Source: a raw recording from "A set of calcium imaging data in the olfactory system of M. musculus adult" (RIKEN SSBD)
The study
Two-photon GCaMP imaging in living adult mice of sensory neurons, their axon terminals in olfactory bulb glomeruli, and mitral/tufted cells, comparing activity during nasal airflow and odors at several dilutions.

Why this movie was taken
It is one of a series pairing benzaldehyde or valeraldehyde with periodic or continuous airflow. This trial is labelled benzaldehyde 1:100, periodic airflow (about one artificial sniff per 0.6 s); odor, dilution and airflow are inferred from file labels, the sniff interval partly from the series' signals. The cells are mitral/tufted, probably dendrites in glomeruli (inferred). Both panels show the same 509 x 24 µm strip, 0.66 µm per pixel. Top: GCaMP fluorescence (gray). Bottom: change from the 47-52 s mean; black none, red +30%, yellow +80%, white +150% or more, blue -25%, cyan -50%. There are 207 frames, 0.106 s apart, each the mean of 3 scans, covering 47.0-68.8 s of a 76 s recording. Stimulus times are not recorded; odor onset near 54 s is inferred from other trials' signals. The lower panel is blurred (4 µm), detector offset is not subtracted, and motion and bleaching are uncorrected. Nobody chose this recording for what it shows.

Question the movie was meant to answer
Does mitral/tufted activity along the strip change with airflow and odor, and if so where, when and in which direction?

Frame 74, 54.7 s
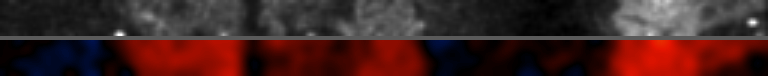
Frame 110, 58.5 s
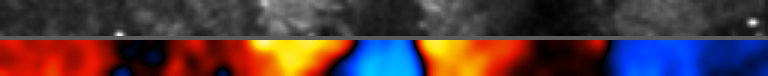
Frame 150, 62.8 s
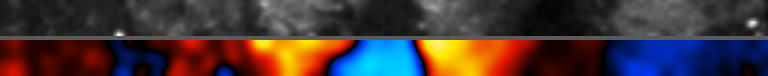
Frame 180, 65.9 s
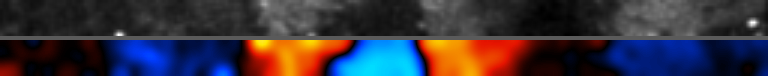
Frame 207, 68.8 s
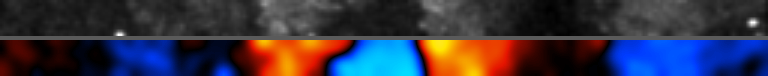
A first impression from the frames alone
At the 61.2 s switch one excited group has its troughs filled while the other loses its peaks. Seen, from the measured notes: the later-phase tufts pulsed between about 45 and 70% above the mean during the response. After 61.2 s they averaged about 74% with only 9 points of ripple, so the level moved to or just above the old peaks and mainly the dips vanished; the kymograph through this group shows the dark stripes weakening as it brightens. The group on the other side of the middle patch lost over half its ripple but eased to 40-50%, toward its old troughs. Inference: the same loss of ripple may have opposite causes. The later-phase group was probably held down each sniff by phasic inhibition that then stopped, whereas the other was probably driven up each sniff by odor that then stopped. The ripple in an excited glomerulus need not be excitation.

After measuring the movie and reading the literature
Stopping benzaldehyde puffs fills one group's activity dips
In one group of olfactory-bulb output dendrites, in three of three benzaldehyde recordings, activity did not fall when the odor puffs stopped but rose to or above its earlier peaks as its dips filled in, which suggests, without proving, that each puff had been briefly holding it down.

The cause is untested: these movies contain no sensory terminals and no drug block. What can be tested is whether the ripple of two excited groups is made of peaks or dips.

Mitral and tufted dendrites usually pulse with each sniff, and a ripple in an excited glomerulus is naturally read as repeated excitation. The first reader proposed that at 61.2 s group B has its dips filled while group A loses its peaks, from opposite causes. The switch is best read as odor offset, ten sniff periods after onset; stimulus times are not recorded.

For B this holds in 3 of 3 benzaldehyde movies. Troughs rise 0.55-0.58 and peaks 0.13-0.22. At the first missing puff B rises, in all three; none of 29 frames in the next second falls below its old mid-level. In the same pixels, valeraldehyde evokes direct excitation that collapses within about a second after offset, in 3 of 3 movies, so the calcium sensor is fast enough. In periodic flow B falls at 7 of 9 later puffs in each trial; the exceptions are the two build-up puffs. With continuous flow that count is uninformative (5 of 9), because onset timing is uncertain.

For A the evidence divides. Its peaks fall with level troughs in the two periodic trials, and it still dips at the missing puff; 7-8 of 10 frames then lie below its mid-level. That speaks for the reader. But with continuous flow, where airflow makes no ripple, A stays well above its old troughs for a second. Its ripple is also inverted from rest during odor and lies within 18-23° of B's in the periodic trials, although 61° apart in the continuous one. A possible reconciliation is that airflow alone keeps producing smaller dips in A: its phase after benzaldehyde stays inverted in 2 of 2 periodic trials, and after valeraldehyde in 0 of 2.

Averaging three scans and whole regions blunts extremes equally on both sides of offset and cannot make a step; additive bleed from the right patch would have the wrong phase in periodic flow.

Two causes remain close: phasic inhibition in the bulb, or a brief loss of sensory input at each strong puff. Glutamate imaging found that suppressive mitral/tufted signals mostly follow reduced input (PMC8059884). Sustained firing after odor (PMC7485133) and sniff-linked inhibition (PMC7378796) are known. What is left as new is the inverted puff response in a persistently excited group. The likely source paper could not be read. Limits: one field, probably one animal, three benzaldehyde trials.

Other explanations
R1, sensory-input dips: strong puffs push receptor neurons toward block or adaptation, or benzaldehyde antagonises them, while residual odor drives them between puffs and afterwards. For: M, strongly excited first, is silenced to about -0.73; PMC8059884 found suppressive mitral/tufted signals nearly always with reduced glutamate input. Against: nothing measured; untested here. About 35-40%.

R2, the reader's opposite causes (B disinhibited, A driven up each sniff and then released). For: in 106 and 107 A falls at the missing puff and most later frames lie below mid-level. Against: A and B share odor phase within 18-23° in 106 and 107 (61° in 104), A is inverted from rest, and its troughs fill in 104. About 20%.

R3, delayed excitation or rebound after each puff, with a long final rebound. For: peaks come late in the cycle; early build-up of B happens in steps. Against: the plateau lasts many seconds. About 18%, overlapping the first reading.

R4, artefact. Three-scan averaging (0.106 s, about 5.6 frames per cycle) and spatial averaging blunt extremes equally before and after, so they cannot create a step; black subtraction scales dF/F but not its timing. No ripple before odor in 104; in periodic flow the right patch is in opposite phase, so additive bleed cannot make the dips; valeraldehyde shows the opposite result in the same pixels. Below 3%.

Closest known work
Nearest: PMC8059884 (passages read), glutamate and calcium imaging on mitral/tufted dendrites. Same: facilitating, adapting, suppressive and tonic responses, including increases returning slowly after odor offset. Differs: no trough-filling at offset or phase inversion in the passages read; favours an input origin over lateral inhibition. Left as new: puff dips in a persistently excited group, shown by its rise when a puff is missing.

PMC7485133 (passages read): review stating that one projection-neuron class shows sustained firing after odor. No puff-locked dips in the passages read.

PMC7378796 (passages read): sniff-locked excitation and inhalation-linked hyperpolarization; GCaMP6f decay about 150 ms. No offset test in the passages read.

PMC5179112 (passages read): respiration-linked excitation followed by inhibition; electrophysiology with optogenetic input.

PMC3610170 (passages read): offset sniff bursts in awake mice can mimic responses; here the sniff period is fixed.

PMC6397952 (abstract only): cells responding to concentration decrements; OFF-like, not opened.

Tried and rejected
Slow indicator decay: rejected by the valeraldehyde collapse in the same pixels. Saturation: about 0.03%. Uneven ROI: sub-ROIs of A and B agree. Sniff rate change: period 0.598 and 0.597 s. Phase drift: referenced to the right-hand patch. A one-rule onset for all six movies replaced the hand-set onsets of a check. It moved times by up to 0.1 s and withdrew the earlier claims that A and B share phase within 30° in all movies, and that four groups in 104 dip together (their peaks spread over 0.05-0.15 s). Opposite causes: disfavoured, not excluded. Not runnable here: sensory terminals, GABA-A block.

